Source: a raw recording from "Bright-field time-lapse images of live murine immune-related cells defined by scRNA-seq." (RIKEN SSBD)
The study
The depositors filmed single live mouse cells, isolated each with an automated cell picker and profiled it by single-cell RNA sequencing, which gave its type. One set covers three cell lines (T cell, leukemia, hematopoietic progenitor), apparently imaged as a mixture (inferred from the file name); another covers primary blood CD4+ T, CD8+ T and B cells.

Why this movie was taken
It is one recording of many, made to pair label-free images with sequencing-defined types, and was not chosen for any event. It follows one cell typed as the T cell line. Greyscale transmitted light, Nikon Ti2-E, 20x objective, one focal plane; there is no reporter, and brightness is optical contrast that depends on focus. 30 frames, 1 min apart, 0 to 29 min. The single panel is a 32 x 32 µm crop, enlarged 4x from 100 x 100 px (0.08 µm per pixel as shown; original sampling 0.32 µm), so fine detail is limited. Contrast is fixed; no frames were dropped or averaged. The crop appears re-centred on the cell each frame (inferred), so travel cannot be read and surrounding objects may shift. No treatment or control is recorded; medium, temperature and substrate are unknown.

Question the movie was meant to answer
What do the shape, size, outline and internal bright-field texture of this cell look like over 29 min, and do they change?

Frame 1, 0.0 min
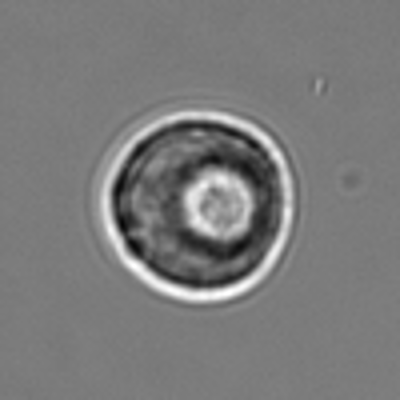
This is a single cell of a mouse T cell line, a proliferating lymphoid cell that normally grows in suspension. Its plasma membrane rests on a cortex of actin and myosin, whose tension rounds the cell up when it is not spreading or crawling. Inside, T-line cells typically carry a large nucleus with a thin surround of cytoplasm holding mitochondria, ribosomes and vesicles. With no label or stimulus, the movie asks how stable this architecture is over half an hour: whether the cell polarises, ruffles, blebs, divides or dies.

At the start the cell is rounded and unpolarised, about 13–14 µm across, with no uropod, lamellipodium or bleb. Its closed, sharp outline suggests an intact membrane, though bright field cannot prove viability. The margin is slightly flattened on one side, where darker cortical patches lie, perhaps local folds or organelles. The cytoplasm looks mottled, as expected of a crowded interior.

The most distinctive structure is an off-centre round body about 5–6 µm wide, with a bright rim and granular centre. It could be a large vacuole or a nuclear feature, but a spherical cell also acts as a lens, so this single focal plane cannot decide. I see no resolved chromosomes or cleavage furrow.

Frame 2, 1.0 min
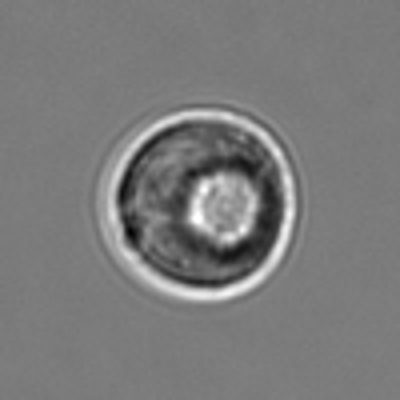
The cell holds its rounded, unpolarised state through the first minute, so its cortex is still balancing internal pressure, with no protrusion, bleb or furrow. Its diameter changes too little to separate real shrinkage from a small change in focus or tilt, since the bright edge has also softened.

The interior is less static. The cytoplasmic mottling has a different pattern, and the two dark patches at the flattened margin now look more like a single one. In a living cell, organelles are jostled by motor-driven transport and cortical activity, which could remodel texture this quickly. Slight rolling of a loosely held cell, thermal motion or defocus could do the same, so this is not proof of active transport.

The off-centre round body keeps its size and place within the cell, while its rim becomes more uneven, brightest toward the cell centre. Its persistence makes a fleeting optical artefact less likely, but does not tell a vacuole from a nuclear feature or a steady lens effect.

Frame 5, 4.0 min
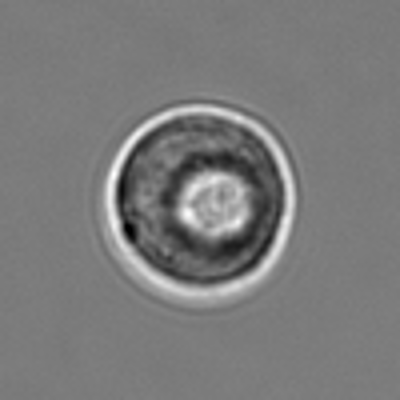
The cell remains a rounded, unpolarised sphere, with its cortex still outweighing any protrusive activity and its overall size unchanged. The flattened margin is a little more pronounced at 2–3 min and has become somewhat rounder by 4 min, which may mean that local cortical tension is evening out, although tilt or focus could also smooth it.

The clearest change is inside. The round body drifts a little each minute, from about 1.7 to 1.1 µm off-centre, so it ends roughly 0.5 µm nearer the cell centre, and the dark zone around it becomes more even. The compact dark patch meanwhile stays at the same site on the margin, which argues against the whole cell simply turning in the image plane. The cytoskeleton may be repositioning a nucleus or vacuole, but slight rolling out of plane, or a shifting lens effect, could produce the same drift.

The patch's persistence favours a real cortical fold or inclusion over passing texture. The finer mottling still reshuffles between frames without a consistent direction.

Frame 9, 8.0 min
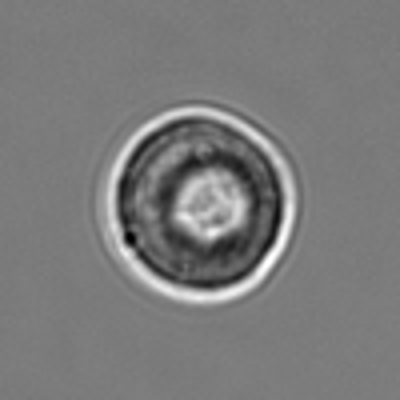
The cell is still rounded and unpolarised, but its cortex is not perfectly uniform: shallow flattening appears on one side at 5 min, relaxes by 6–7 min, and returns at 8 min as two flatter arcs meeting at a blunt corner. These arcs depart from a circle by only about 0.3 µm. Small local imbalances in actomyosin tension or membrane attachment probably cause this. Nothing extends outward, so it is not a bleb or lamellipodium, and a tilt of the cell could contribute.

The dark patch becomes more compact and, between 6 and 8 min, shifts about 1.3 µm along the margin after a smaller move the other way. It may be an inclusion or fold carried by cortical flow, or the cell may be rocking; this weakens my earlier case against rotation.

The round body jitters by a few tenths of a micrometre from minute to minute, but its inward drift continues: it is about 1.1 µm off-centre at 4–6 min and 0.8–0.9 µm at 7–8 min. Slow repositioning of an internal structure or slow rolling of the cell would both give such a trend. Its rim turns more angular by 8 min while its granular centre changes every minute, which suits a deformable body or a shifting lens effect.

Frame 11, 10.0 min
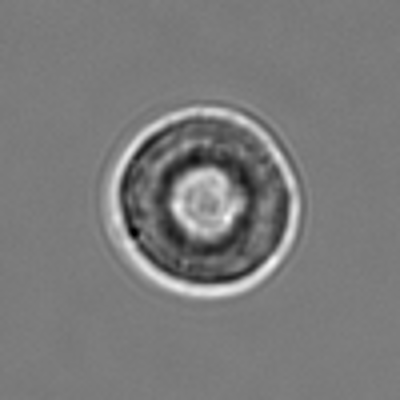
The cell keeps its rounded, unpolarised state to 10 min, with small shape changes still passing around its cortex. The flattened arc on the lower side at 8 min rounds out, while the one on the upper side persists and is deepest at 10 min, when the cell is about 6% longer than wide. Local actomyosin tension is probably being redistributed, though slight rocking could look similar. There is no protrusion or bleb, and no clear change in size to suggest swelling or shrinkage.

The dark patch on the opposite margin almost stops, moving only about 0.3 µm relative to the cell, so its earlier slide was not the start of steady cortical flow or rolling.

The round body loses its angular rim by 9 min, then gains a notch at 10 min as it moves about 0.75 µm within a single minute toward the patch side, continuing its inward drift until it lies nearly concentric with the cell. Because the patch barely moves in that minute, turning of the whole cell in the image plane cannot explain the step. The dark zone around the body also becomes more even. Such symmetry fits a lens contribution from the rounded cell, but a nucleus or vacuole shifting inside it remains possible.

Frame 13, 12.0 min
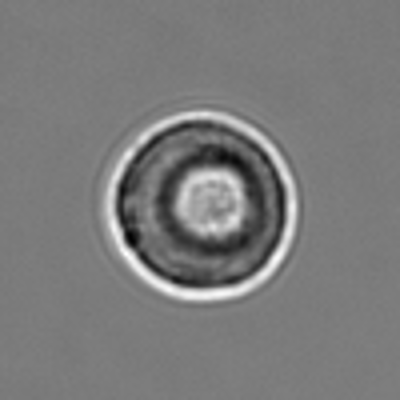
The cell rounds up further while staying unpolarised: the flattened upper arc fills out by 11 min and the outline is nearly circular at 12 min, without swelling or a protrusion. Cortical tension has probably evened out again, so these flat arcs look like transient imbalances, not the start of polarity. A small tilt could contribute, since the margin beside the dark patch blurs and broadens at 11 min, then sharpens.

The round body loses its notch by 11 min, and its rim is again more complete at 12 min. It drifts away from the dark patch, ending nearly 1 µm off-centre. Leaving the centre while the outline becomes rounder weakens a purely symmetric lens explanation and favours a real internal structure, though tilt remains possible.

The patch moves roughly half a micrometre along the margin and back, suggesting rocking or local jostling over sustained cortical flow. The cytoplasm looks smoother by 12 min, but focus may explain that.

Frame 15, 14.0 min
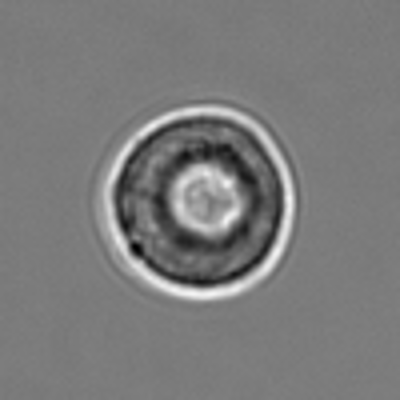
The cell stays rounded and unpolarised, and overall as near to circular as it was at 12 min, but its cortex is still locally uneven. A shallow flattening opposite the dark patch is faint at 13 min and clearer at 14 min, while the patch side meets its neighbour at a blunt corner. Small imbalances in actomyosin tension probably persist without deforming the cell as a whole, which at 14 min is only about 2–3% longer than wide. Nothing protrudes and overall size is unchanged, though the broader edge beside the patch suggests that tilt contributes.

The patch slides along the margin in the same direction in both minutes, about 1.4 µm in all. Counting its return from 11 min, it has travelled roughly 2 µm in three minutes, its longest sustained move so far. It remains compact, so it is probably a fold or inclusion carried by cortical flow or by turning of the cell. The round body drifts only a few tenths of a micrometre and gives no clear sign of turning with it.

The body's rim opens on the side facing the flattened arc at 13 min and becomes notched there by 14 min, while the dark zone around it becomes patchier. Deformation of a real body could do this, as could refraction through the altered cell surface.

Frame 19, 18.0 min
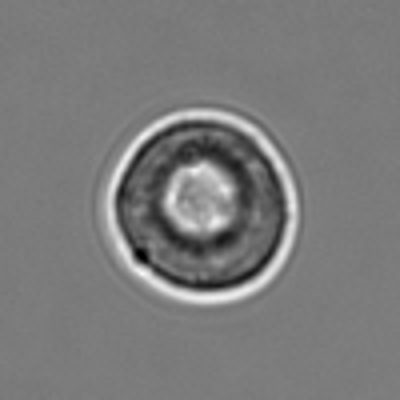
The cell remains rounded and unpolarised, with its shape still fluctuating around a constant size. The flattening opposite the dark patch softens by 16 min, then returns at 18 min, while flatter arcs and blunt corners appear elsewhere. Shifting actomyosin tension could do this, but the margin shows a blurred, doubled edge at 17 min that is gone a minute later, so brief tilt or movement probably contributes.

The patch slides almost 1 µm along the margin by 16 min, then reverses, ending slightly past its starting point. This argues against steady one-way cortical flow and favours rocking or back-and-forth cortical movement. By 18 min the outline kinks beside it, which suits a fold or inclusion anchored at the surface.

As the patch reverses, the round body also shifts by about 1 µm, but roughly the opposite way. Rigid in-plane turning alone cannot explain this; out-of-plane rolling or independent internal movement could. The body's notch has closed by 16 min, but its rim is uneven and angular again by 18 min, so its deformation, real or refractive, is reversible.

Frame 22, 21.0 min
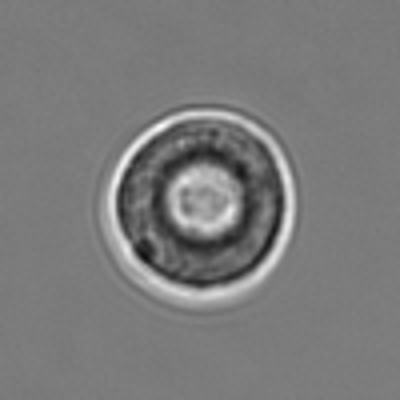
The cell stays rounded and unpolarised, and another bout of uneven cortical shape peaks and subsides. The flattening opposite the dark patch and the kink beside it are strongest at 19 min, when the cell is about 7% longer than wide, the largest departure from a circle so far. They ease at 20 min, leaving a nearly circular outline at 21 min. Local actomyosin tension has probably evened out again, with no clear change in size and nothing protruding.

The patch hardly slides along the margin, but from 20 min it becomes broader and paler and reaches farther into the cytoplasm. The cell edge beside it thickens and blurs at the same time, so slight rolling or tilt is the simplest explanation. A surface fold relaxing, or an inclusion moving inward, could contribute.

The round body's angular rim becomes rounder by 19 min but is notched on one side; the notch closes by 21 min as the body settles to within about 0.25 µm of the cell centre. The notch coincides with the least circular outline, so refraction through the surface remains possible for this episode, as does real deformation. In the dark zone above the body, a ring-shaped granule about 1.5 µm across is distinct at 19 min and no longer resolved at 20–21 min, as a vesicle leaving the focal plane would be.

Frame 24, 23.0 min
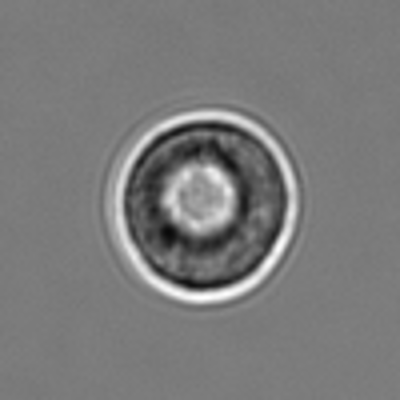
The cell stays rounded and unpolarised with no protrusion, but its long-lived cortical landmark drops out of view. The dark patch is still at the margin at 22 min, narrower again, so its broadening by 21 min was not the start of a steady inward move. By 23 min it is gone from that site.

A second dark spot appears beside the round body at 22 min, about 2.5 µm inward of the patch, and is larger and darker a minute later. Because both are present together at 22 min, the patch did not simply travel there. Rolling probably carried the patch out of focus and the inner spot, perhaps an organelle, into it. The blurred edge beside the patch sharpens at the same time, and the ring-shaped granule above the body is resolved again at 22 min and lost by 23 min; both fit a change of tilt or focus. A fold flattening out remains possible.

The outline, nearly circular at 21 min, becomes uneven again by 23 min, with flatter arcs on two sides and about 6% elongation. The round body's rim turns beaded and the dark zone around it patchier, while the body shifts about 0.4 µm away from the centre. Rolling, cortical tension or both could produce this.

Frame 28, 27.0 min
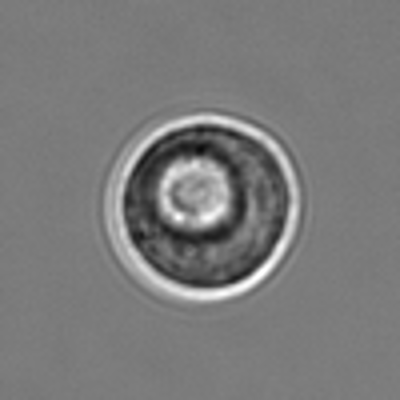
The cell stays rounded and unpolarised, and the bout of uneven cortical shape seen at 23 min passes. Flatter arcs meeting at blunt corners at 24 min round out by 26–27 min, giving the most nearly circular outline of the recording so far; this fits transient actomyosin imbalance, perhaps with some tilt, since the margin near the old patch site broadens again. The apparent diameter is now about 13.1–13.2 µm, 2–3% below its value over the first 22 min, too little to tell slight shrinkage from a change of focus.

The dark spot beside the round body is gone by 24 min, while a smaller, compact one lies just inside the margin. A faint spot already lay about 1 µm from that site at 23 min, when the larger one was still in view, so the compact spot is more likely a different organelle brought into focus than the same inclusion displaced over 2 µm; one-minute sampling cannot prove it. From 24 to 27 min it slides roughly 1.5 µm along the margin and becomes less distinct, as slow rolling or local transport could produce.

The round body turns angular at 25 min, then rounder with a beaded rim by 27 min. It drifts outward from about 0.7 to nearly 1.4 µm off-centre just as the cell becomes most circular, further weakening a purely symmetric lens explanation. Faint curved striations opposite it could be cytoplasmic structure or diffraction.

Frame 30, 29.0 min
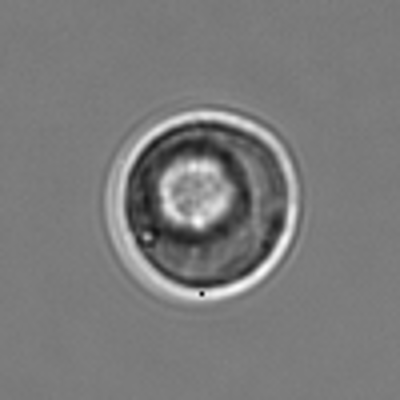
The cell ends the recording rounded and unpolarised, with an apparent diameter about 2–3% below the start. A slight flattening at 28 min only partly eases by 29 min while the doubled margin narrows, again fitting a small tension imbalance or tilt.

Near the small spot inside the margin, a bright centre with a dark surround appears by 28 min and persists. It lies roughly 1 µm from where the dark spot was a minute earlier, so it may be the same granule or a neighbour. A refractile vesicle or lipid droplet crossing the focal plane would reverse contrast this way. Dark patches appear at the opposite margin by 29 min, probably other inclusions or folds brought into focus by rolling. The single-pixel black dot on the rim is probably a camera artefact.

The round body stays about 1.3 µm off-centre, on roughly the other side of the cell from where it began, while its rim and granular centre keep changing. Beside it, a striation sharpens into a continuous arc, perhaps a nuclear boundary or a diffraction fringe.

Over 29 min, the overall architecture is stable while cortex and interior fluctuate, with no visible division, blebbing or lysis; viability remains unproven.

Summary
A rounded suspension lymphoid cell generally keeps its shape because actomyosin tension in the cortex opposes internal pressure, while its organelles keep moving. This cell stays round and unpolarised, about 13–13.5 µm across, from 0 to 29 min. Its cortex is not static: shallow flat arcs and blunt corners are clearest at 8–10, 18–20 and 23–24 min and ease by 12, 21 and 26–27 min. They depart from a circle by only about 0.3 µm, and the cell is never more than about 7% longer than wide. Uneven cortical tension probably causes them, with some contribution from tilt.

Inside, a round body 5–6 µm wide starts about 1.5 µm off-centre, lies nearly central at 10 and again at 21 min, and ends about 1.3 µm off-centre on roughly the other side, while its rim and granular centre keep changing. A dark patch at the margin slides back and forth but with a net advance of roughly 2 µm by 19 min, broadens by 21 min and leaves its site by 23 min. Other inclusions then appear, including a spot with a bright centre at 28–29 min. Slow rolling of the cell probably explains part of this. No protrusion, bleb, furrow or lysis is visible.

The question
The movie answers this partly. It clearly shows a closed, nearly circular outline: compare 0, 14, 21 and 26 min. The apparent diameter is about 2–3% lower from 23 min to the end than before, a sustained but small step that focus or tilt could produce, so real shrinkage is not shown. The shape changes only slightly and reversibly, as in the flat arcs at 10 and 19 min that are absent at 14 and 21 min. The internal texture does change: the cytoplasm is mottled, the round body shifts and its rim alters, and marginal inclusions come and go, as at 0, 21 and 29 min. The movie cannot separate internal remodelling from rolling or focus, identify the round body, or prove viability. One cell also cannot define what is typical of the T cell line; in three other recordings of that line the cells flatten and indent more strongly, so this one is unusually smooth.

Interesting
1. The round body keeps its size but crosses the cell, shifting about 2.6 µm relative to the outline between 0 and 29 min. The motion is jittery, with single-minute steps up to 0.8 µm, yet its trend is sustained in one direction at roughly 0.1 µm per minute. It may be a nuclear feature or vacuole moving internally or carried by rolling, or partly a lens effect. A lens effect alone is less likely: the body is well off-centre when the outline is most circular, its regularity does not follow the cell's roundness, and another T-line cell and a leukemia cell with a similar bright rim show no such body. A further T-line cell contains a sharply bounded, vacuole-like round structure of about 5 µm. I am confident of the displacement, not the identity. A DNA dye, a vacuole or membrane dye and z-stacks would distinguish these.

2. The cortex flattens and recovers over several minutes without polarising, which may reflect fluctuating actomyosin tension. In cytotoxic T cells, reducing Arp3 lowers cortical tension and produces blebs [PMC7028084]; none form here, which is compatible with an intact, tense cortex but does not measure it. My confidence is low to moderate, because tilt can mimic the flattening. Fast 3D imaging of labelled actin and myosin, with and without a myosin inhibitor, would test this.

3. A spot near the margin shows a bright centre by 28 min, suggesting a refractile vesicle or lipid droplet crossing focus, and a ring-shaped granule elsewhere is resolved at 19 and 22 min but not between. The link of either to the earlier dark patch is unproven. My confidence is low. Focus series with a neutral-lipid dye and a lysosomal dye, plus a surface-bound bead to report rolling, could settle it.

